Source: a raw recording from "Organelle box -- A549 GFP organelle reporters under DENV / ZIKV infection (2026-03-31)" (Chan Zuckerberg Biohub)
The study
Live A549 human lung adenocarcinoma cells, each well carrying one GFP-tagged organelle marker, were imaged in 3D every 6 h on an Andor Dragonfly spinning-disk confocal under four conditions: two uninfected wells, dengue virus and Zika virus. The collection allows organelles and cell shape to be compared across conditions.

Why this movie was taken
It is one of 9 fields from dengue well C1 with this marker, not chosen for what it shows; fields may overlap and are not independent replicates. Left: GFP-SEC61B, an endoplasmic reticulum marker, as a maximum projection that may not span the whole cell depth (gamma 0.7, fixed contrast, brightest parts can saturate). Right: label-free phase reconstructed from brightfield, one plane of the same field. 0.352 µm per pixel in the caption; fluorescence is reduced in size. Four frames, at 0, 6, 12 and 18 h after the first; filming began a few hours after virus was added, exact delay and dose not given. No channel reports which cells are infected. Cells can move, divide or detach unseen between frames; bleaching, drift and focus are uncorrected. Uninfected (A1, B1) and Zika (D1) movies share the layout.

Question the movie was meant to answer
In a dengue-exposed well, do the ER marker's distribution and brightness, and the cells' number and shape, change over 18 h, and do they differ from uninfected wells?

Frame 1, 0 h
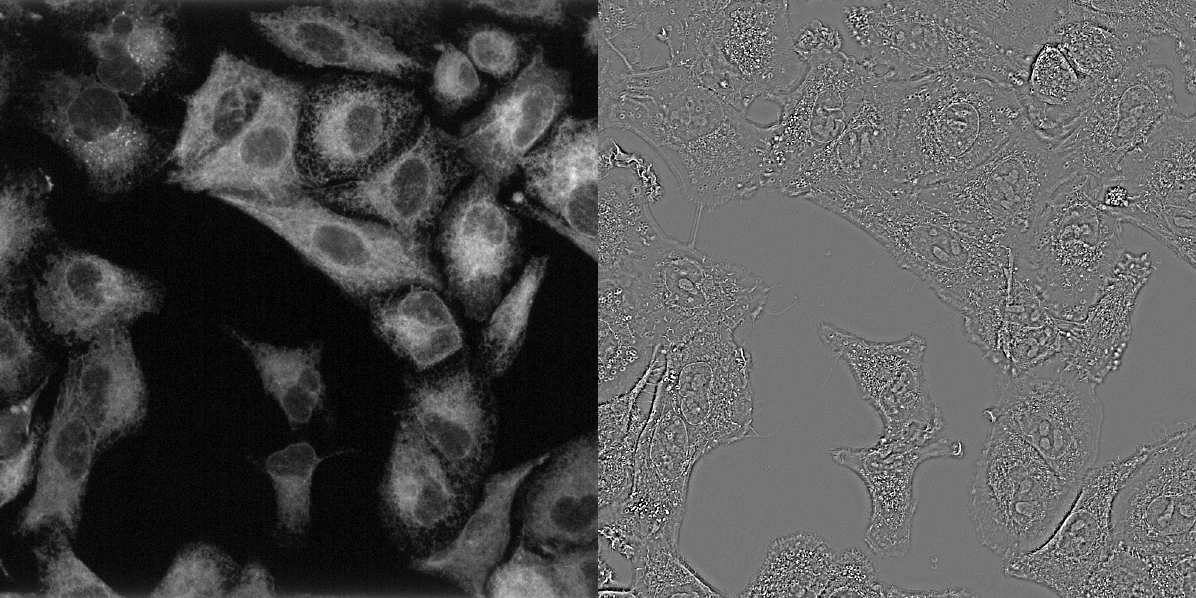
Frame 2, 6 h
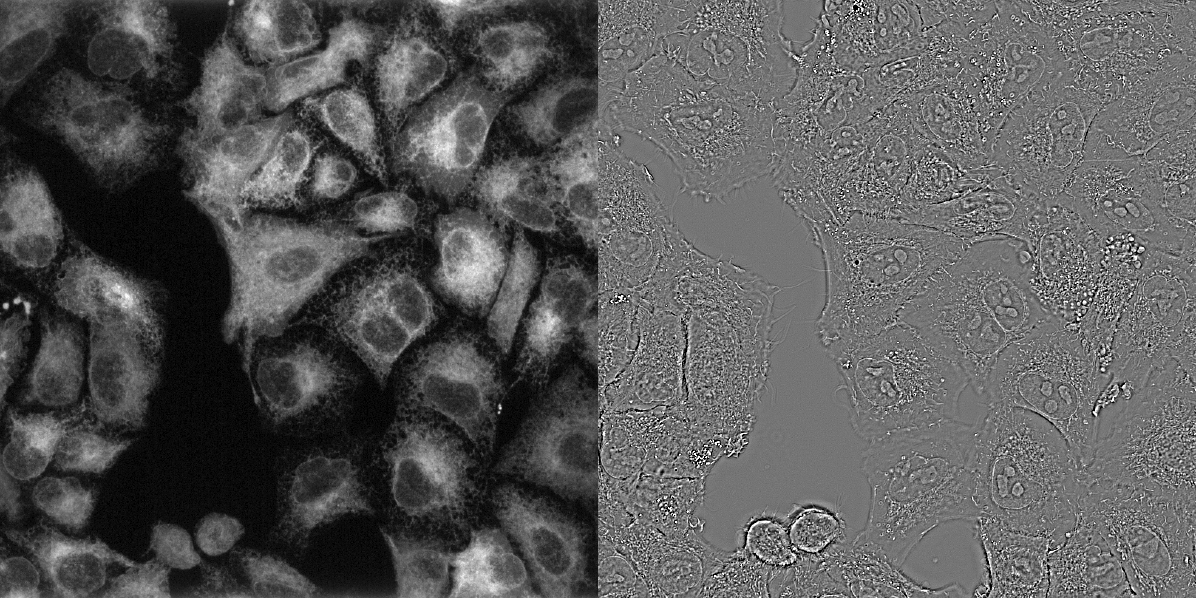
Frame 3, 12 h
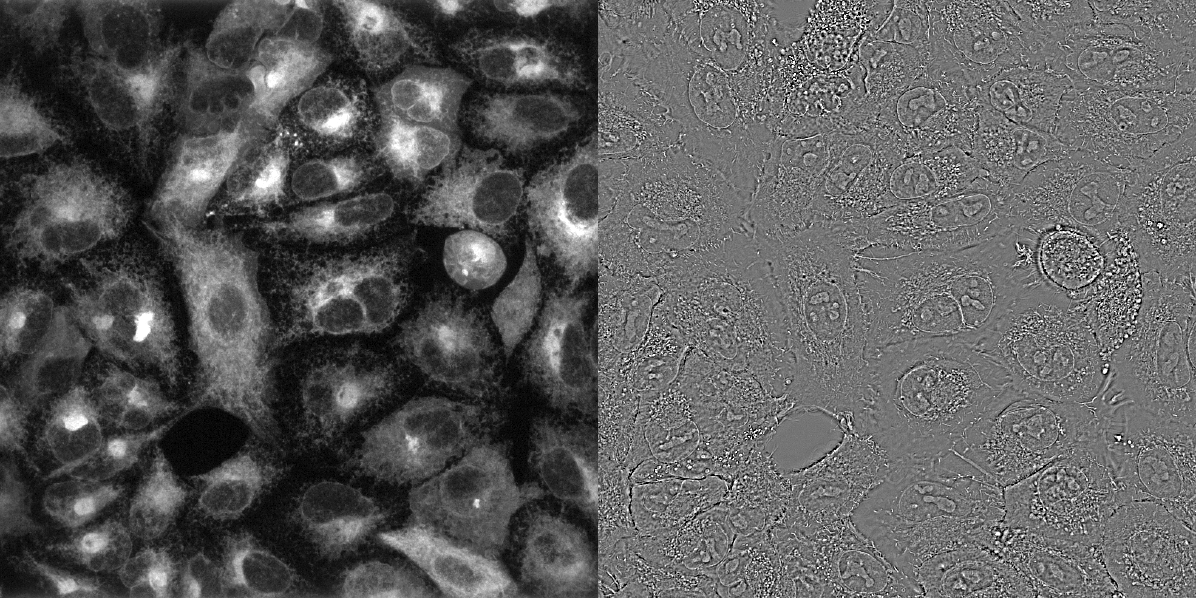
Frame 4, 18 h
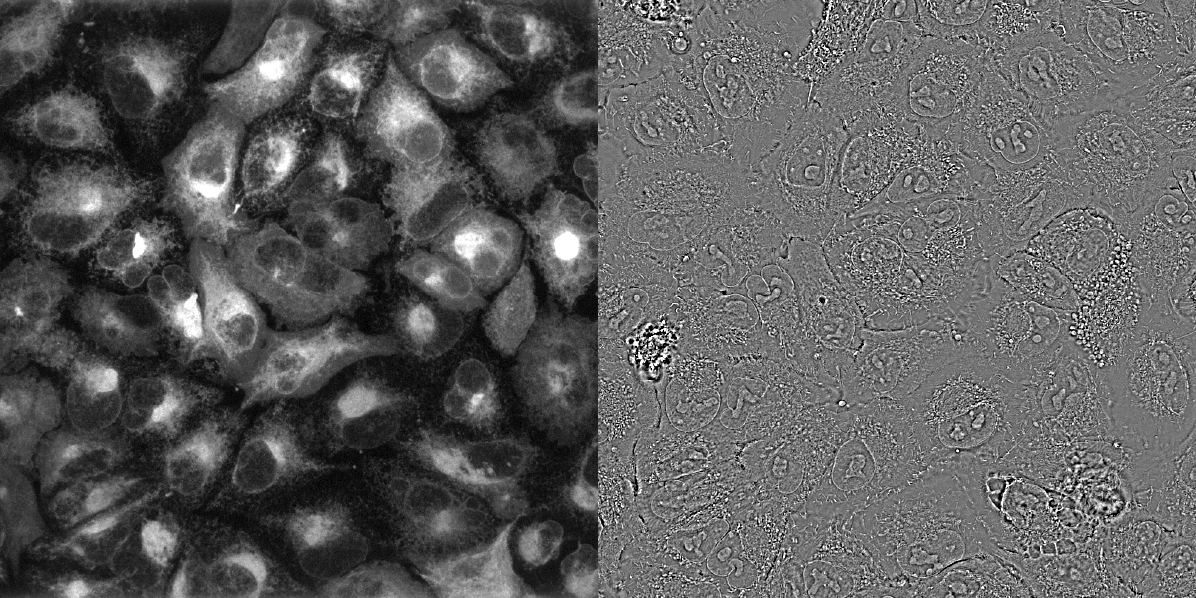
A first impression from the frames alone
SEC61B-bearing ER condenses into one dominant juxtanuclear mass per cell while the peripheral network survives. Seen: graded ER at 0 h gives way to compact, often saturated masses by 12 h that persist at 18 h, with fainter tubules still reaching the margins. The earlier counts (5, 25, 44, 49 patches; controls never above 17) make this the main deviation from uninfected wells. Known: dengue makes convoluted membranes and perinuclear replication compartments from ER. Inference: each cell seems to collect membrane at a single site rather than at many scattered sites, which suggests a centring mechanism such as the centrosome or Golgi region. SEC61B marks the rough ER translocon, so its enrichment also raises the question of whether translation machinery is concentrated there or simply carried along with packed membrane.

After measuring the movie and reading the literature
Dengue gathers ER beside the nucleus, as known
Twelve hours after filming began, 35 of 43 countable cells in this dengue-exposed field held a bright patch of ER, usually one and beside the nucleus, where uninfected fields showed few compact ones; this fits the ER-derived viral compartment already described for dengue and Zika.

What cannot be tested comes first: nothing here marks infected cells, the centrosome or the Golgi, replication was not blocked, and no z-stack was available. Cause and mechanism are therefore inferred.

What is seen is clear. The ER of these lung cells starts as a graded network, denser on one side of the nucleus. In the dengue-exposed field, compact bright masses number 0, 6, 27 and 26 at 0, 6, 12 and 18 h. Two more dengue fields of the same well and one Zika field show the rise; two uninfected fields never exceed 3. By eye, and not blinded, 35 of 43 countable cells carry a patch at 12 h; 31 have one, 4 have two, and 8 cells have none. The share of GFP inside patches rises from 4% to 19%, against 2-6% in controls, without a matching rise in mean brightness after 6 h. Marker is mainly relocated.

Several measurements temper this. The looser outline used for the cell count also marks ragged patches in about a dozen of some 35 control cells. Patches are more widely spaced than chance at 14 um, but at 10 um the effect is not significant once patch size is allowed for. Closed rings are uncommon, 2 of 46. Fine tubules still reach the margins, yet their contrast falls 10-17% in virus fields and 4-5% in controls: the network persists but may thin.

A maximum projection can brighten stacked ER and could contribute. It does not easily explain compact masses confined to virus wells, since controls were projected alike. Phase texture is smoother inside dengue patches than around them, unlike control patches, though Zika at 12 h is near neutral. Crowding is unlikely: an equally full control has few masses.

The best explanation is the flavivirus replication compartment, and it is already known. In SNB19 cells, Zika condenses ER into one compartment by a dented nucleus and DENV-2 does likewise. Live HeLa imaging shows central ER compartments for Zika and reports them for dengue. Sec61beta-GFP forms a bright dsRNA-associated crescent in Zika-infected U87. One-sided clustering at the microtubule-organising centre is reported in A549 for Zika and West Nile.

The reader's centring idea is thus published and contested: dependent on microtubules and HDAC6 in one study, independent of microtubules in another, with a centrosome role in ring shape in a third. These frames cannot choose, nor can they say whether translation machinery is concentrated. What remains is a live A549 example for dengue with matched controls.

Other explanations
1. Thickness or focus peak in the maximum projection (about 0.05). A projection can turn stacked ER into a bright patch, and 2.0x outlines in controls are partly that. It would not readily give 19-38 compact masses per dengue field at 12-18 h against 0-3 in controls made the same way. Phase texture is lower inside patches (ratio 0.83-0.89 in dengue at 12-18 h; control patches 1.02-1.22), but one plane, and the patches differ in size between conditions. AGAINST: ZIKV_4 at 12 h is 0.96, close to no difference. Only the z-stack settles it.

2. Crowding (under 0.03). A1 field 6 reaches 0.83 coverage at 18 h, main 0.81, with 4 against 32 bright masses.

3. Well-specific stress, inoculum component or reporter aggregation (about 0.07). Two virus wells show it and two uninfected wells do not, but no mock-inoculum detail is given. Not excluded.

4. Aggresome-like response. Overlaps with the main explanation: reported for Zika and West Nile in A549. It may be how the membrane is gathered.

5. Many scattered sites per cell. Not the main pattern in the main dengue field at 12 h (4 of 35 with two, none with more). It does occur in Zika cells at 18 h. Earlier merging from several sites between frames cannot be excluded.

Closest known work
NEAREST: PMC8699624 (opened, passages read). SNB19 cells; Zika condenses dispersed ER into one large compartment beside a dented nucleus, 60% toroidal and 19% spherical at 24 h; DENV-2 forms similar toroidal compartments, mature at 48 h (the caption of Fig 1g, calnexin and Env, suggests it shows this; figure not seen). Same: dengue, one juxtanuclear ER mass. Differs: fixed stain, other cell line, rings common there and uncommon here.

PMC10754076 (opened, passages read). Live super-resolution ER marker in HeLa; Zika concentrates about half the ER in perinuclear compartments by merging of clusters, over 80% of infected cells at 32 h; dengue said to do likewise (Fig S2, not seen). Same: live ER reporter, central mass, sparser network. Differs: HeLa, other reporter, mainly Zika. It also proposes efficient use of host protein synthesis machinery.

PMC7708840 (opened, passages read). Sec61beta-GFP in Zika-infected U87; bright central ER crescent overlapping dsRNA. Same: reporter. Differs: Zika, fixed, 48 h.

PMC13288479 (opened, passages read). One-sided clustering at the MTOC in A549 with Zika and West Nile, prevented by HDAC6 knockdown or microtubule loss. Same: A549, one-sided. Differs: no dengue result in the passages read.

LEFT AS NEW: only the combination of dengue, A549, live SEC61B and 6 h sampling.

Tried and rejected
A 1.6x threshold does not separate conditions by count (30-78 patches everywhere). The 2.0x outline alone is not specific, so a compactness rule was added after seeing the data. The plain random-placement null overstated the spacing result and was replaced by non-overlapping discs. 'Often ring-shaped' was withdrawn after counting. Mean of dim regions is fixed by its own threshold and uninformative. Patch spacing at 0-6 h does not show multi-site seeding, since controls also have close weak patches. Cell tracking was not attempted at 6 h gaps. A seventh folder of unconfirmed identity (other8) was excluded. DENV_3, ZIKV_2 and the remaining controls were not opened.

